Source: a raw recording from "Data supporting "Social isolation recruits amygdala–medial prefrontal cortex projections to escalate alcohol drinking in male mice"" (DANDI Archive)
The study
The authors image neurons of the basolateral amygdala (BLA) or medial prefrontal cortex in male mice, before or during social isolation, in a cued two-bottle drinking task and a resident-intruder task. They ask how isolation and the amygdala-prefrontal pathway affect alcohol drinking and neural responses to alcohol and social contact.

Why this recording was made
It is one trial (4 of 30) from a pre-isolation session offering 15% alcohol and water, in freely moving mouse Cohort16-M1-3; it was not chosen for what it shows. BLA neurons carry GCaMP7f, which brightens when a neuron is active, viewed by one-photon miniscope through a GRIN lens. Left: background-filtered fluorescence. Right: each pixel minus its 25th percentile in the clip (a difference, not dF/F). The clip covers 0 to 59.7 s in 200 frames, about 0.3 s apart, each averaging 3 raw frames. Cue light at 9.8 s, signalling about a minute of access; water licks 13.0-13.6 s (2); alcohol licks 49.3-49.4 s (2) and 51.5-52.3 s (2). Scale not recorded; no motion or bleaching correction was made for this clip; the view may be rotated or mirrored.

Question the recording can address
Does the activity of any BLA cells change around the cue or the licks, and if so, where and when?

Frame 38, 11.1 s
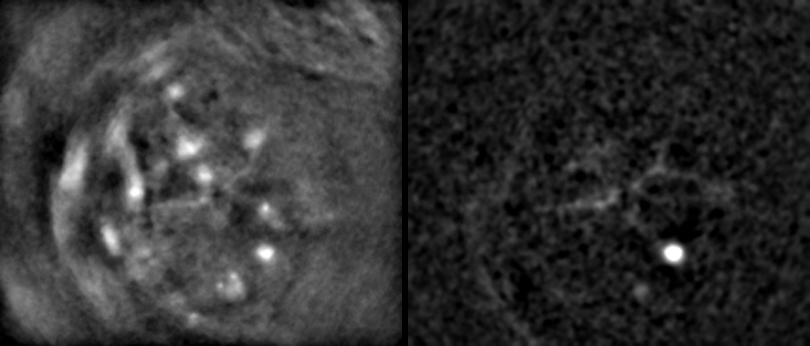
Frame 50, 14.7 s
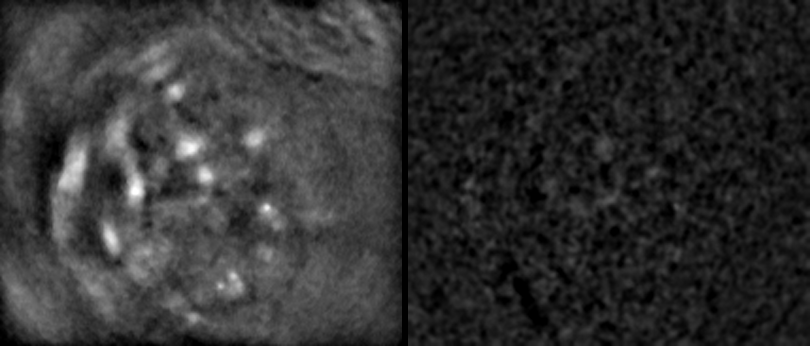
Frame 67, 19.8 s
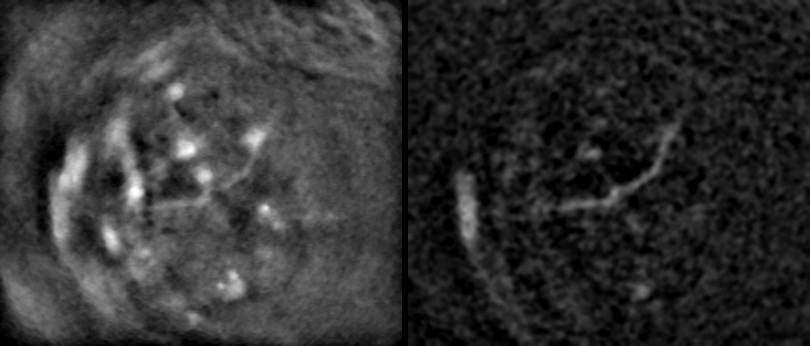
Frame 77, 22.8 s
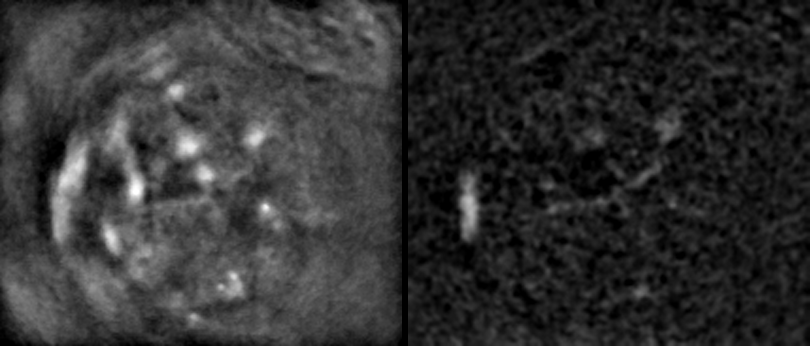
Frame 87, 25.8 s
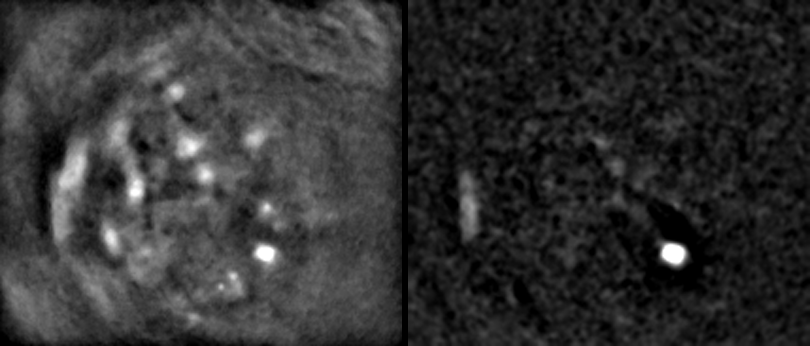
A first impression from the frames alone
The branching process may be a dendrite of the cue-time neuron, with calcium events that the soma does not share. Seen: the process lights abruptly at 11.1, 16.2 and 19.8 s. Its side branch, clearest at 20.4 s, leaves the branch point toward the cue-time soma. At 25.5 s, the frame in which that soma bursts, a faint thin line runs from the branch point almost to it, while the arm toward the far-side soma is no longer distinct. The summary linked the process to the far-side soma, but this frame makes the cue-time neuron at least as good a candidate. Known: dendrites can support local calcium or NMDA spikes that stay out of the soma. Inference: if the link is real, the second and third events are dendritic signals without a visible somatic burst, and the first starts over a second after the somatic burst began. Large branch-wide events with a silent soma would be unusual to see through a one-photon lens. Alternatives are a crossing process of an unseen cell, or a vessel or focus effect, since the flank band steps up at the same moments.

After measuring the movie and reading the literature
Branching process follows edge source, not cue cell
In one minute of one mouse's recording, a thin branching nerve-cell process in the amygdala lit up three times, each time within one video frame of a blurred patch at the lens edge, and rose at none of three bursts of the neuron that fired at the cue, so the claim that it carries signals hidden from that neuron's body is not supported.

The ownership of this process cannot be proved here: that needs the mouse's other 29 trials, raw frames and structural imaging, none of which was available. What can be tested is which source it moves with, in three events of one trial.

A fine branched process lights three times, beginning near 11, 16 and 20 s. These are the left arm's three largest steps, at least three times any other, and they are visible without baseline subtraction. Averaging three raw frames limits timing to 0.3 s, and the stored movie's spatial filter puts dark rings around bright objects. Background brightness does dip at each onset, but only within 50 px of the lit structures, and it dips more around the somata when they burst. That is the filter, not a change of focus, and the filter would not draw a branching line.

The first reader proposed that the cue-time neuron owns the process. The side branch does aim at it and is traceable about half-way. Yet the branch rises at 0 of 3 bursts of that soma, averaging -0.25 with a standard error of 0.66 against +4.6 during process events. The soma rises at 0 of 3 process events, though at the first it was already bright. The faint line at 25.5 s is first of 36 directions in that frame, but over three bursts p is about 0.10. A short inner neurite remains possible. The far-side soma is no better: the left arm and side branch rise at none of its five events.

The band at the lens edge shares all three step times. In an unselected census of 1216 patches, 16 match all three times where chance gives 0.14, and nine of them lie on the band. Edge sources are stretched along the rim, unlike central cells, and long GRIN lenses are known to blur peripheral somata. One neuron, with a distorted soma at the edge and neurites crossing the centre, is the simplest reading.

Several measurements weaken it. No line bridges band and process. The band decays over 13 s, against 4-5 s in the process. That is the expected direction for a thicker part, but very slow. The band's step relative to the left arm rises from 0.65 to 1.21, and its steps correlate 0.40 with image contrast. A separate cell active at the same moments would also fit.

With the cue link unsupported, nothing here calls for dendritic spikes withheld from a soma. Visual cortical work found only 1.4% of tuft events without a somatic event. What remains is one ordinary example, and a caution against assigning a process to the nearest sharp soma.

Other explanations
1. Dendrite of the cue-time neuron with dendrite-only events, about 4%. For: aim of the side branch; inner stretch at bursts. Against: 0 of 3 bursts raise the branch. A dendrite whose somatic signal fails to invade is not strictly excluded.
2. Dendrite of the far-side soma, about 5%. For: the right arm ends beside it. Against: left arm and side branch rise at 0 of 5 far-soma events examined (left -0.2 to -2.5); of the right arm, only the part overlapping the soma rises.
3. Process of an unseen cell, with the band a separate synchronous neighbour or another part, about 27%. Cannot be separated with 3 events.
4. Focus, motion or vessel, about 4%. For: static contrast rises at two onsets (+0.016, +0.009; sd 0.009), not at the middle one (p 0.13); mean background falls at all three (-0.08, -0.18, -0.23) more than at any circular shift. Against: the fall lies within 50 px of the lit structures (-0.17 to -0.93), is near zero beyond, and is larger around the cue and far somata at their bursts, so it is the band-pass filter's surround; six static bright structures show no consistent step.
5. Dendritic spikes in the band's cell: not needed, since the band rises too; 0.3 s sampling cannot order them.

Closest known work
Nearest: PMC6974354 (passages opened). Two-photon GCaMP6 in V1 layer 5 neurons: branches, trunk and soma strongly correlated, 1.4% of tuft events without a somatic event, slower kinetics in the soma. Same: branches light together, thin parts decay faster. Differs: identified cells, cortex, two-photon. Left as new: only one more example, in a one-photon amygdala recording, with ownership unproven.
PMC12048154 (passages opened): long GRIN lenses show astigmatism; processes visible only centrally and peripheral somata blurred. Same optical pattern; differs in two-photon and preparation.
PMC4166350 (passages opened): NMDA spikes and plateaus in spiny neurons including amygdala; plateau calcium fills a branch while the soma is depolarised. Not in vivo.
PMC6664352 (passages opened) and PMC7384547 (opened, no match for 'dendrit'): nothing bearing on this.
Abstracts only: PMC12318034, PMC13475495.

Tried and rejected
Whole-clip correlation of arms and somata: the right arm overlaps the far soma (r 0.62), so segments and event steps were used. Single-frame spoke tests favoured the cue link but weakened on averaging. My earlier wording that nothing happens to background brightness was wrong: it dips at all three onsets, and a distance test then traced this to the filter surround. Hand-chosen regions were replaced by a whole-field census. Onset order was not pursued at 0.3 s sampling. The cross-movie ridge search is too insensitive to show absence.

